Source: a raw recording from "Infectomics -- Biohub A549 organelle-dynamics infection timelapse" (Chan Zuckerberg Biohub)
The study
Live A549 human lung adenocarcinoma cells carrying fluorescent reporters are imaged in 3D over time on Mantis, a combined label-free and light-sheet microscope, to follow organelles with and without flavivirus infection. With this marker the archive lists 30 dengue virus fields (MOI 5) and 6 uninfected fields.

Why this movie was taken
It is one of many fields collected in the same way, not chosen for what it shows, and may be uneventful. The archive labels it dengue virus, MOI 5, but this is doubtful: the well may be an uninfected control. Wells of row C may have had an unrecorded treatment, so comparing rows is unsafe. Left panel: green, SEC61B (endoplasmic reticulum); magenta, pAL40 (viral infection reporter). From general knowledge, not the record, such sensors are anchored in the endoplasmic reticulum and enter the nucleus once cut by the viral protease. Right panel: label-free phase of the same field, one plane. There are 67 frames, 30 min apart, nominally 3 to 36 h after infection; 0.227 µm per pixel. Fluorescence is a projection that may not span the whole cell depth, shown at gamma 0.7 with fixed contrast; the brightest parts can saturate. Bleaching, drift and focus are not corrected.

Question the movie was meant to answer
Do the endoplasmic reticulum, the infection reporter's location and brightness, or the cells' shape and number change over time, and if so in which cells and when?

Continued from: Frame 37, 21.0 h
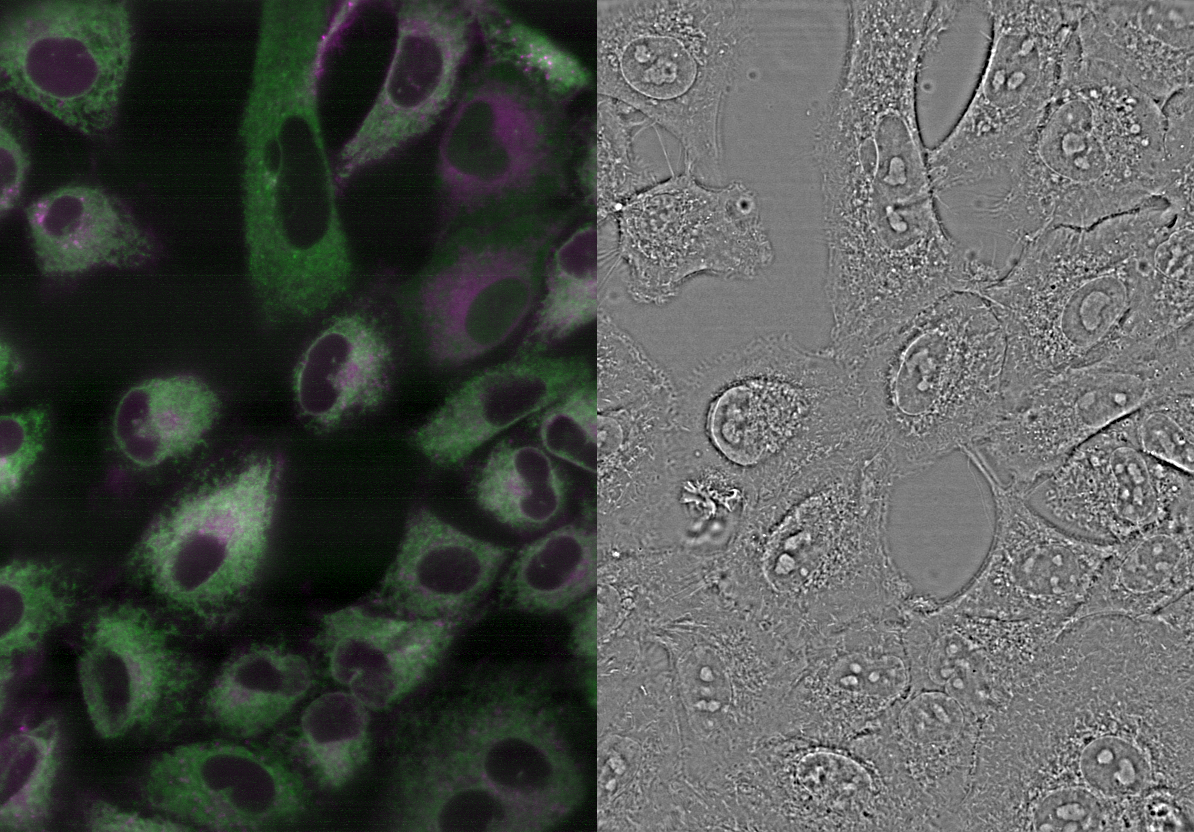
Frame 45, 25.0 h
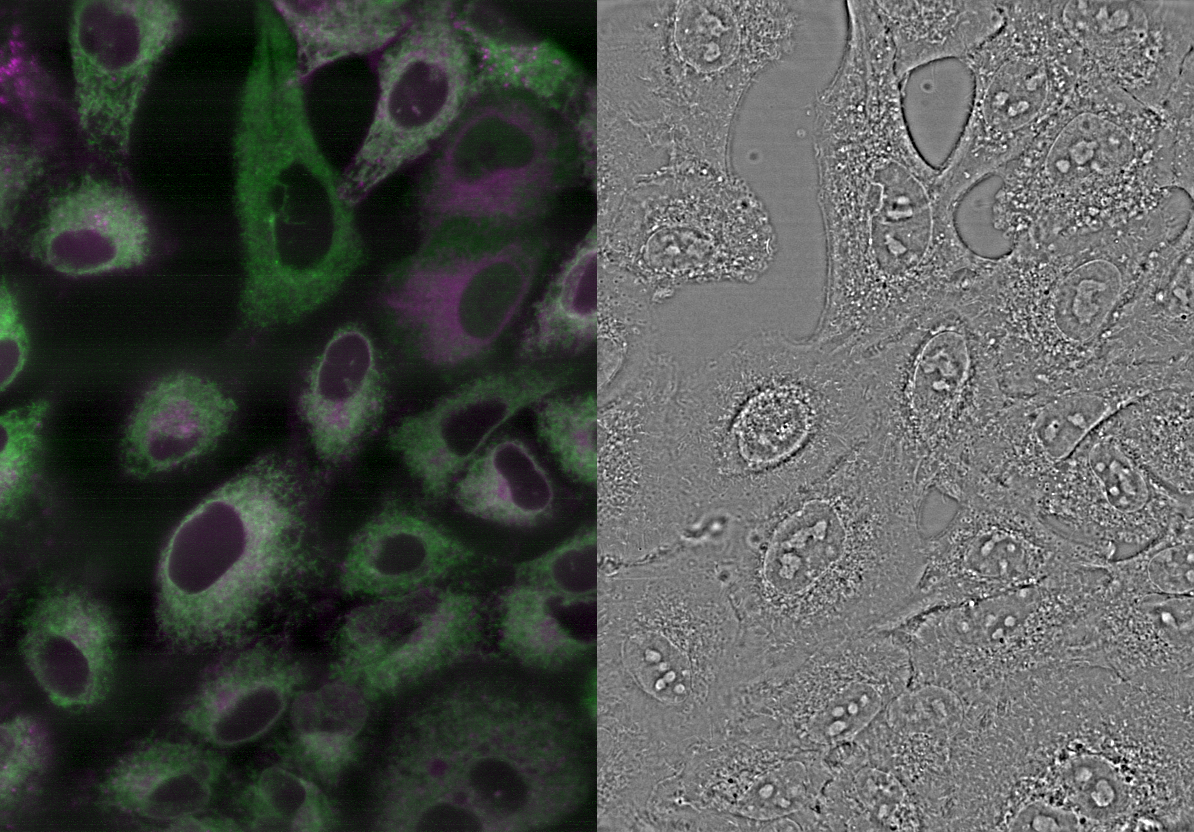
The cells keep proliferating and closing gaps. The bottom-edge cell with the kidney-shaped nucleus lost its nuclear outline by 21.5 h, and by 22.5 h two daughters with rebuilt nuclei stood apart; the cleft between them then closed as they spread. Neighbours have shrunk the central opening to a sliver, and the upper reporter-rich cell pushes a rounded front into the space beside it. The large two-nucleus cell at the bottom right has not divided; from about 22 h dark, probably fluid-filled bodies gather around its nuclei.

The large cell below the central pair drew in its pointed end while its nucleus became a larger, smooth oval by 22.5 h and stayed so, probably from flattening or cell-cycle growth. In the right-hand central cell, puncta moved from the nuclear notch to one end and the nucleus straightened, linking the cluster to the indentation. In its left-hand sister, puncta and ER now overlie much of the nucleus, so that is not nuclear entry.

No nucleus clearly gains reporter by 25 h. A similar sensor reached half its maximum nuclear signal at about 14 h in dengue-infected U2OS cells (PMC9640912), and the same reporter fills nuclei from about 9 h in dengue-labelled wells D3 and D4. This strongly favours uninfected cells here.

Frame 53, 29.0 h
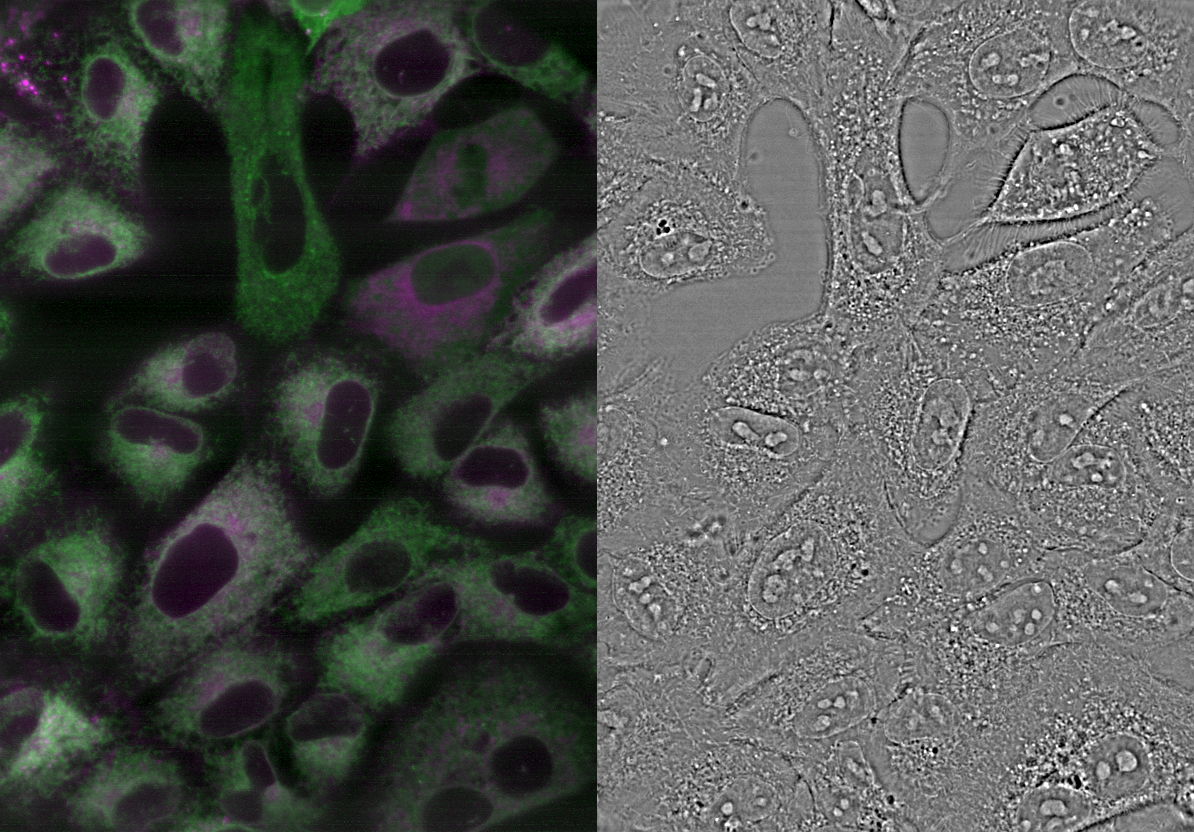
The cells are still cycling. The left-hand central cell was thick and rounding at 25.0-25.5 h, and by 26.5 h it was two daughters with SEC61B-rimmed nuclei. Their notched nuclei, indented around puncta clusters, then grow and lengthen as the pair spreads, as expected in early G1. The cytoplasm I noted over its nucleus at 25 h was therefore probably thickening before mitosis. The upper cell of the upper-left island divides almost in step: its envelope is gone at 26.5 h as it draws in on retraction fibres, and by 27.5 h two cells with rimmed nuclei stand there. A cell at the top edge, rounded at 25.5-26.0 h, probably divided too.

The upper reporter-rich cell, spread at 28.5 h, has by 29.0 h pulled in onto dense retraction fibres. A dark band crosses its SEC61B and reporter signals, suggesting aligned chromosomes. Losing a distinct nucleus here probably reflects envelope breakdown and is not reporter entry.

A central cell's rounded edge now occupies the last sliver of the central gap. In the far-left lower cell, the nucleus has moved to one edge while ER fills the opposite side, perhaps a sign of polarisation.

No interphase nucleus clearly gains reporter, and continued division at 29 h further favours uninfected cells without proving it.

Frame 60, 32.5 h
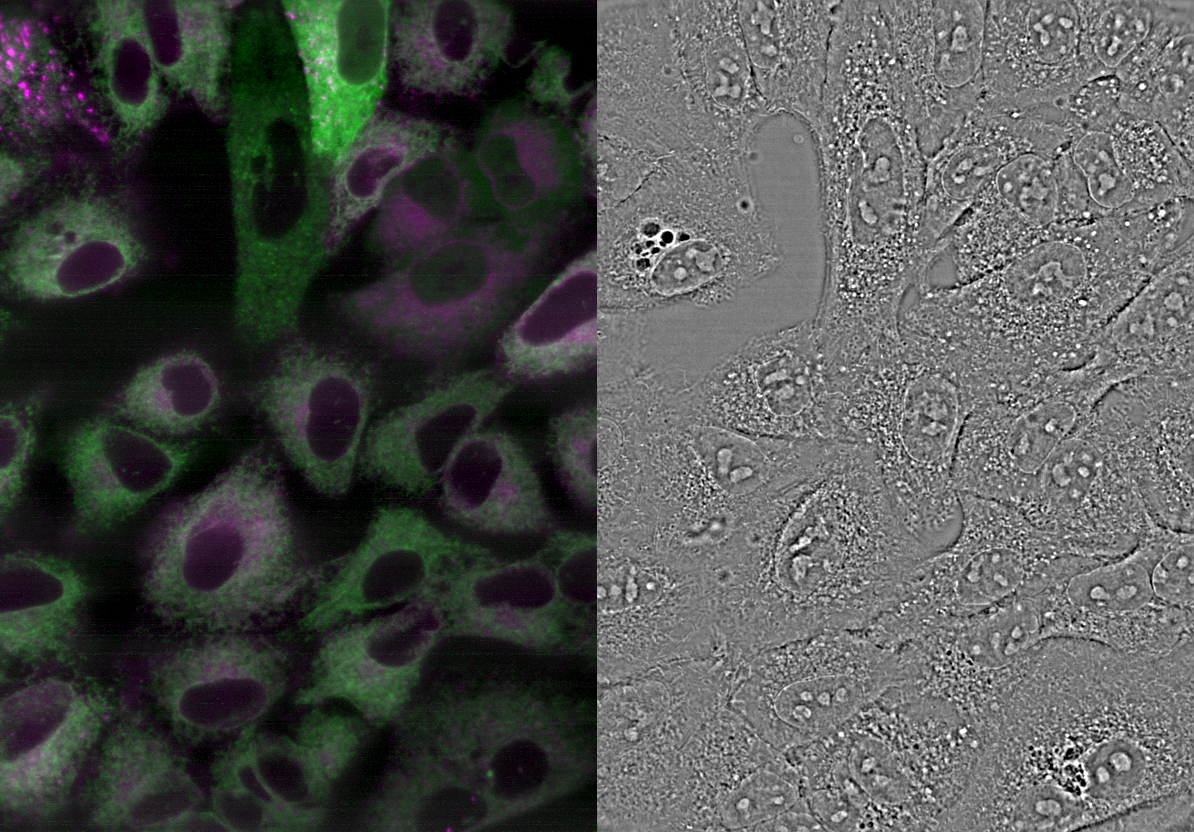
The population is still dividing at 30 h. The upper reporter-rich cell's dark band was indeed aligned chromosomes: by 29.5 h it had furrowed into two blebbing halves, as expected in cytokinesis, and by 30.0 h its daughters were re-spreading. Their nuclei are now enclosed, with reporter gathered beside them, arguing against nuclear entry. The top-right cell rounded by 30.0 h and by 31.0 h had become two daughters. The lower one spreads into the hole beside the tall SEC61B-rich cell, so division helps fill open ground; its kidney-shaped nucleus becomes clearer by 32.5 h. At the site of the central gap a smooth crescent shows again from 30.0 h, either a small reopening or a very thin lamella.

In the upper-left cell, bodies that exclude SEC61B enlarge beside the nucleus from about 31.0 h. Their dark phase centres, opposite to the bright, dense nucleoli, suggest fluid-filled vacuoles, perhaps swollen endosomes, more than lipid droplets. One vacuolating cell is not evidence of infection.

A cell with very bright SEC61B and many reporter puncta has moved in from the top edge, probably reflecting high expression. No interphase nucleus clearly gains reporter, so uninfected cells remain likelier.

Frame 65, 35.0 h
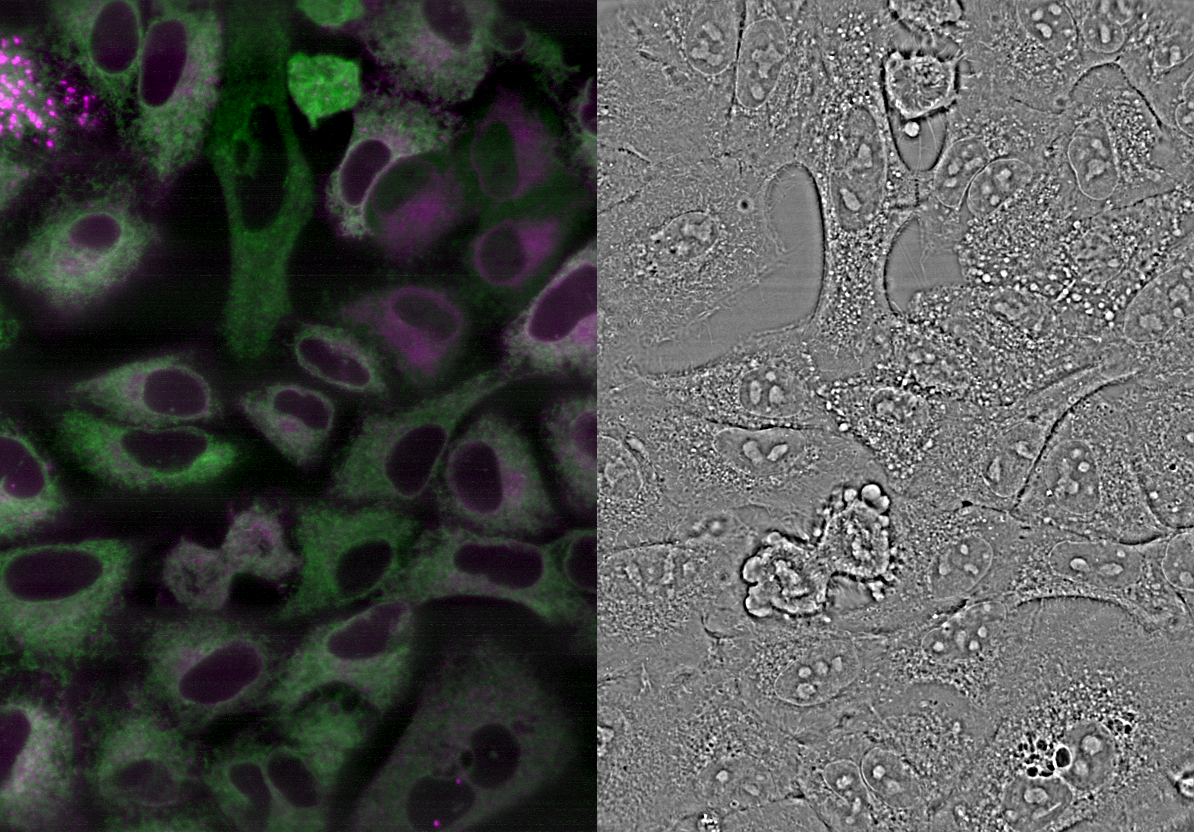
The cells put through three divisions at nearly the same time. The right-hand central cell, the large cell below it and the lower reporter-rich cell draw in between 33.5 and 34.0 h. The first and third each form two daughters by 34.5 h, with nuclei rimmed by SEC61B by 35.0 h. The large cell is slower: its chromosomes are still aligned in a plate at 34.5 h, and by 35.0 h it has furrowed into two blebbing halves, as expected in cytokinesis. Its oval nucleus had swollen further at 33.0 h, so the long enlargement was probably pre-mitotic growth.

The SEC61B-bright cell at the top edge retracts at 34.5 h, and by 35.0 h two compact bodies occupy its place. They are probably daughters, but death is possible.

In the upper-left cell, the vacuoles merge into one large body by 33.5-34.0 h and are nearly gone by 35.0 h, only small dark bodies remaining. This favours reversible endosomal swelling, perhaps with fusion. In the undivided two-nucleus cell at the bottom right, the dark bodies that have gathered since about 22 h persist, and one has swollen between the nuclei.

Reporter remains outside the new nuclei, so uninfected cells stay likelier.

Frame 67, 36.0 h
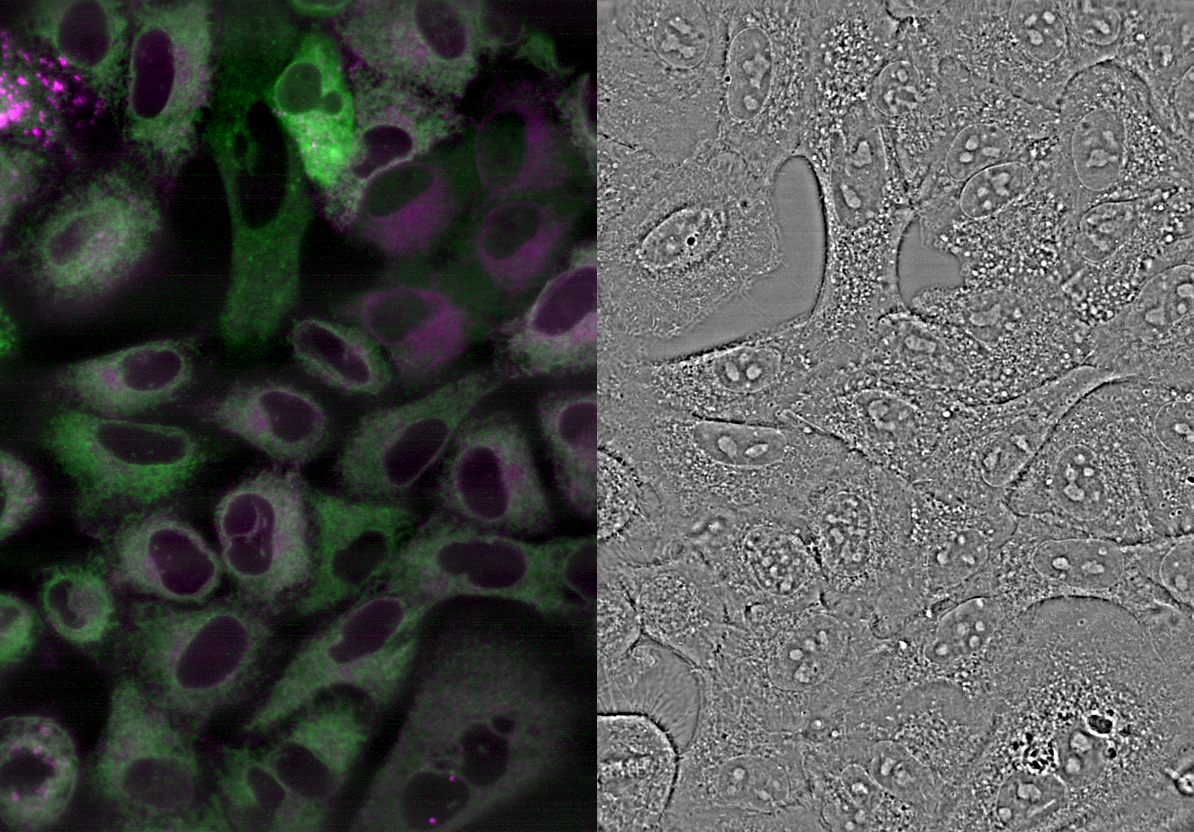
The cells are still dividing at the end of the recording. The large cell's blebbing halves complete division: by 35.5 h the daughters are smooth and re-spreading with SEC61B-rimmed nuclei, and by 36.0 h phase shows many small nucleoli, consistent with ribosome production restarting. One nucleus holds an inner SEC61B loop, probably an envelope fold. The far-left lower cell goes from spread at 35.0 h to rounded at 35.5 h and two small daughters at 36.0 h. The bottom-left cell has just rounded up, its chromosomes apparently gathered in a plate-like band with reporter puncta around the ER-free centre, so it is probably near metaphase. A left-edge cell has also drawn in, perhaps entering mitosis.

The SEC61B-bright compact body spreads with an unevenly lobed nucleus, favouring division over the death I considered, with possible chromosome missegregation. In the upper-left cell, ER and reporter now overlie a nucleus still outlined in phase, so this is not nuclear entry.

No interphase nucleus clearly gained reporter over 33 h, whereas the same reporter fills most nuclei in dengue-labelled wells D3 and D4 from about 9-14 h. With a normal ER network, uninfected cells are by far the likeliest, though failed infection in this well cannot be excluded.

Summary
These A549 cells behave as a proliferating, motile epithelial population. Their ER, marked by SEC61B, forms a network continuous with the nuclear envelope. It is largely excluded from the spindle region at mitosis, then re-encloses the daughter nuclei, usually within 0.5-1 h of rounding. Daughters flatten, often along the mother's retraction fibres, which in other cells act as a memory of the mother's footprint (PMC7614879), and their nuclei enlarge.

Divisions came in clusters: five by 7.5 h, two at 13-14 h, three at 16-18 h, then further ones from 18.5 h to the end, totalling about 20 clear cases plus a few probable ones at the field edges. At least one cell is in mitosis at 36 h. Between divisions, cells cycled protrusions and tails. Division, spreading and crawling filled most of the open ground, from about a quarter of the field to a few per cent: the central gap shrank from about 2,400 µm² at 3 h to 370 µm² at 21 h and was covered by 27-29 h, although a smooth crescent, perhaps a thin lamella, showed there again at 30-33 h. About 18 cells in view became about 35, with some entering across the edges.

If pAL40 is a protease sensor, cleavage should send reporter into nuclei. Here it stayed mainly cytoplasmic, with early puncta. Nuclear reporter was typically 0.4-0.6 of the neighbouring cytoplasm from 3 to 36 h and exceeded it in no nucleus measured; apparent overlaps generally resolved as overlying cytoplasm.

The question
The movie largely answers it. Cell number rises and shape changes continually (3.0, 12.0, 21.0 and 36.0 h). The ER reorganises at each mitosis, as at 5.5 and 13.5 h, but shows no lasting, population-wide remodelling. No interphase nucleus clearly gains reporter. Both signals dim by more than half by 13 h and puncta become sparse; the uninfected field in well C2 fades in much the same way, so this is probably mostly bleaching. A reporter-rich cell with bright puncta at the upper-left edge from about 25 h is an exception in brightness, not evidence of cleavage.

Uninfected cells are by far the likeliest explanation. In dengue-labelled wells D3 and D4 of the same experiment, reporter enters nuclei from about 7-9 h and commonly reaches two to six times the cytoplasmic level, close to the 8 h onset reported for a similar sensor in U2OS cells (PMC9640912). An insensitive sensor is therefore unlikely; failed infection in this well, or a labelling error, would look the same.

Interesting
1. The large bottom-right cell with two nuclei was not seen to divide in 33 h while neighbours did. It became very broad, and dark vacuole-like bodies gathered around its nuclei from about 22 h. It may be a polyploid cell in arrest or senescence. Confidence is high for non-division and low for cause. DNA content, a FUCCI cell-cycle reporter, p21 and β-galactosidase staining would test this.

2. Puncta clusters sit in nuclear notches, and one nucleus pinched and rejoined repeatedly (9.5-13.5 and 19.5-21 h). It straightened when its cluster moved by 25 h. Centrosome-directed forces may indent soft nuclei. The association is fairly secure, the cause speculative. Centrosome and lysosome labels, with dynein or microtubule inhibition, would test it.

3. Reporter puncta fall from about a tenth of the cell area at 3 h to under a hundredth by 18 h, while diffuse signal persists. The uninfected C2 field and well D3 lose theirs too, and cells that enter later from outside this field still carry bright puncta. This points to repeated illumination more than to infection, although dilution by division and lysosomal clearance may contribute. LysoTracker, bafilomycin and sparsely illuminated control fields would separate these.

